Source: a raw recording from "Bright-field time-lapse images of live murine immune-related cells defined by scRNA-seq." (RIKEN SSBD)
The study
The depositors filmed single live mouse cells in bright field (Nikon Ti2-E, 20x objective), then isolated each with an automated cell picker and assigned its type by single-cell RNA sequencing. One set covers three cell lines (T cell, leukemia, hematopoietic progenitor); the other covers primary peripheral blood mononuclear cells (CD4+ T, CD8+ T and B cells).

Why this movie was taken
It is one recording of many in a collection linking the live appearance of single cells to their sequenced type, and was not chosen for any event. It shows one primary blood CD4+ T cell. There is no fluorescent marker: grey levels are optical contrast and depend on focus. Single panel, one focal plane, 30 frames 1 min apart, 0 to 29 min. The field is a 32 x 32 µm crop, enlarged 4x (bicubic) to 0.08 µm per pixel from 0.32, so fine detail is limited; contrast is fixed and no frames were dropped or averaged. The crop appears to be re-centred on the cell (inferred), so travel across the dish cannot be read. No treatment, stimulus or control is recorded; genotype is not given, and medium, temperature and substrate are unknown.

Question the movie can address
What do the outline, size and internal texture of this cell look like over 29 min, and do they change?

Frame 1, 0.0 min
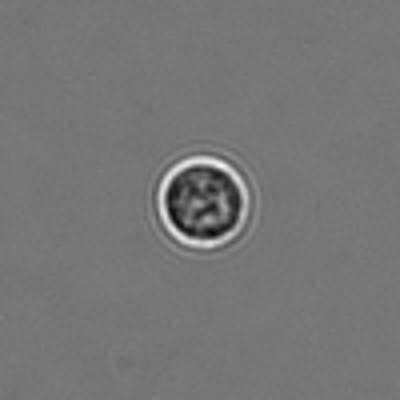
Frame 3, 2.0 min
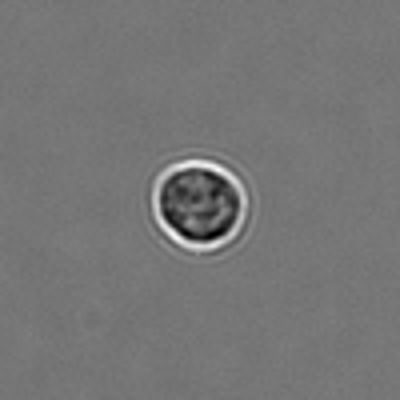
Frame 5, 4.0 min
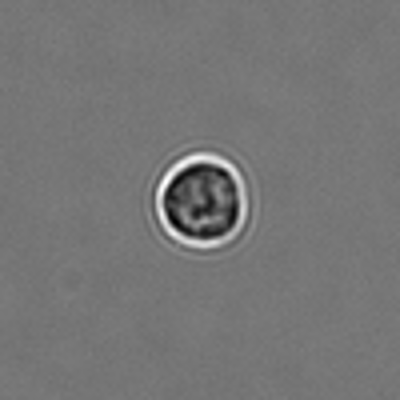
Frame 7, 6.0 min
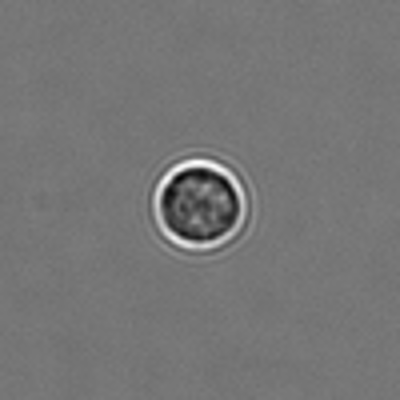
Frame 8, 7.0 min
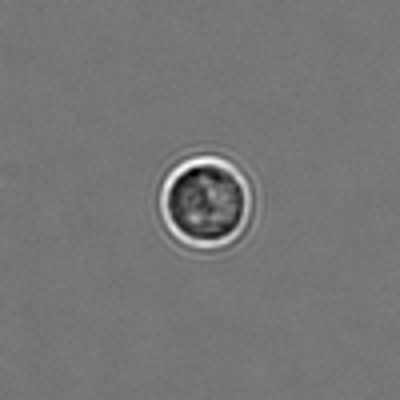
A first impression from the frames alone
A faint background spot may reveal travel that re-centring hides: drift, then a near-stop, then renewed movement. Seen by eye, at the limit of contrast: a weak ring shifts upward relative to the cell at 0 to 6 min, by very roughly 14 µm, then leaves the crop. A similar ring enters near the lower left at 15 to 16 min and moves up by very roughly 25 µm until about 23 min. It then stays nearly in place from 23 to 27 min and shifts up again at 28 min. Inference: if the ring is a mark on the optics or the dish, the cell moved downward at a few µm per minute, paused for about 4 min, then resumed. The background says travel cannot be read, and no note used this cue. The pause falls within the calmest stretch of the outline, and the renewed shift comes just before the corner at 29 min, so travel and surface deformation may be linked. Passive flow, stage drift or an independently floating particle would look the same. The early and late rings may not be the same object.

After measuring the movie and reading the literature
Background pattern reveals a blood cell's hidden travel
Although the movie keeps the cell in the middle, its faint background shows that this one mouse blood T cell shifted about 74 µm across the camera view in 29 minutes and nearly stopped for about 4 minutes; whether it crawled, was carried, or the stage drifted cannot be told from this crop.

What cannot be tested comes first. The uncropped recording is not available and this crop shows no neighbour, so the cause of the motion is inferred. The motion itself is measured.

The depositors' crop follows the cell, and the first reader guessed that a faint ring sliding past it betrayed hidden travel. Cropping did produce the ring's apparent motion, and that is the point: the ring belongs to a background that stays put while the window moves. There was no averaging; enlargement cannot create whole-pixel shifts that differ every minute.

The rings are real, but the stronger evidence is the whole mottled background. With the cell masked it registers in 29 of 29 steps, and in the same 29 when the rings are masked too. Direct comparison over two minutes closes exactly in 28 of 28 pairs, while frames from different movies do not match. The shifts fall on whole camera pixels. The early and late rings are different marks.

Read this way, the cell moved 12.8 µm down in the first 6 min, 30.4 µm by 16 min, 25.9 µm by 23 min, then stayed within about 1 µm net until 27 min before moving 5.8 µm more. The pause is unlikely under two surrogates (p 0.012 and 0.0018).

Registration worked in five of five other movies (one weak step in one). All six cells, from five plates, moved net downward, which points to a shared set-up bias such as convection, tilt or stage drift, though this was noticed afterwards. I favour passive carriage with a brief hold, at about even odds. Several measurements speak against it: scatter in two movies exceeds my Brownian estimate, step residuals are positively correlated in all six, two other cells look deformed as active cells do, and a single edge-cut neighbour in plate8_76 did not share that cell's motion. The neighbour argues against stage drift in that movie only.

Slow phases are not a general finding: only plate8_76, besides this movie, passes both tests. A link between travel and surface deformation is not established, since two outline measures disagree and other movies give opposite signs.

Naive T cells that diffuse, swim or adhere intermittently are known (PMC10562802), as are spontaneous pauses (PMC5747518). No paper for this dataset was found. What remains is practical: travel on the sensor can be read from these crops, and should be checked for drift before it is called migration.

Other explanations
1. Active crawling or swimming with a pause (about 25%). For: uneven speed, pause, 2 µm reversal at 15-16 min, speeds within the known range; deformed cells in 2 other movies. Against: this cell is mostly round with no lasting front; 6 of 6 cells go the same way; no stimulus recorded.

2. Stage or dish drift relative to a sensor-fixed pattern (about 20%). Not testable in this movie, which has no neighbour. For: shared downward direction. Against: rates differ several-fold, motion stops and reverses; in plate8_76 one edge-cut neighbour stayed within a few pixels at 15-16 min while the filmed cell moved 29 px.

3. Independently floating particle (<2%). Masking the rings leaves 29 of 29 shifts unchanged.

4. Eye noise (<1%). Excluded by contrast and negative control.

5. Travel linked to surface deformation: not established. Against: mask measure rho 0.04, p 0.85; other movies +0.43 (plate8_76) and -0.42 (B cell), three near zero or weak. For: rim measure rho 0.45, p 0.015, uncorrected and affected by a focus change near 20 min; the pause is the calmest four-step window, but windows including moving steps at 21-23 min are as calm. The outline at 29 min is not exceptional.

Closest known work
Nearest opened: PMC10562802 (passages). Human naive CD4+ T cells: unresponsive cells show only Brownian diffusion, non-adherent polarized cells swim at about 6.2 µm/min, adhesion on ICAM-1 is intermittent, and residual drift washes weakly adhesive cells away. Same: weakly adherent T cells, intermittent motion, drift caveat. Different: controlled substrate and chemokine, human.

PMC5747518 (opened, passages): spontaneous T cell pauses in confinement, tied to Orai1 and Ca2+. Same: stop-and-go. Different: ICAM-1-coated channels, human.

PMC11355451 (not opened, search result): marker-free alignment against stage drift. Same: background registration. Different: corrects the stage rather than recovering a re-centred cell's path.

Left as new: only that travel can be read from these re-centred crops. The biology is not new.

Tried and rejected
Matching camera patterns between movies: 0 of 15 pairs matched, so sensor-fixed against dish-fixed was not settled. Synchronised steps: 1 of 30 tests at p 0.01 or below, near chance. Rolling read from interior texture: correlation with speed -0.01 here. CD4-specific slow phases: not robust to the choice of surrogate. Strict spot detection missed frames. Irregularity at 20 min in a check is inflated by focus.

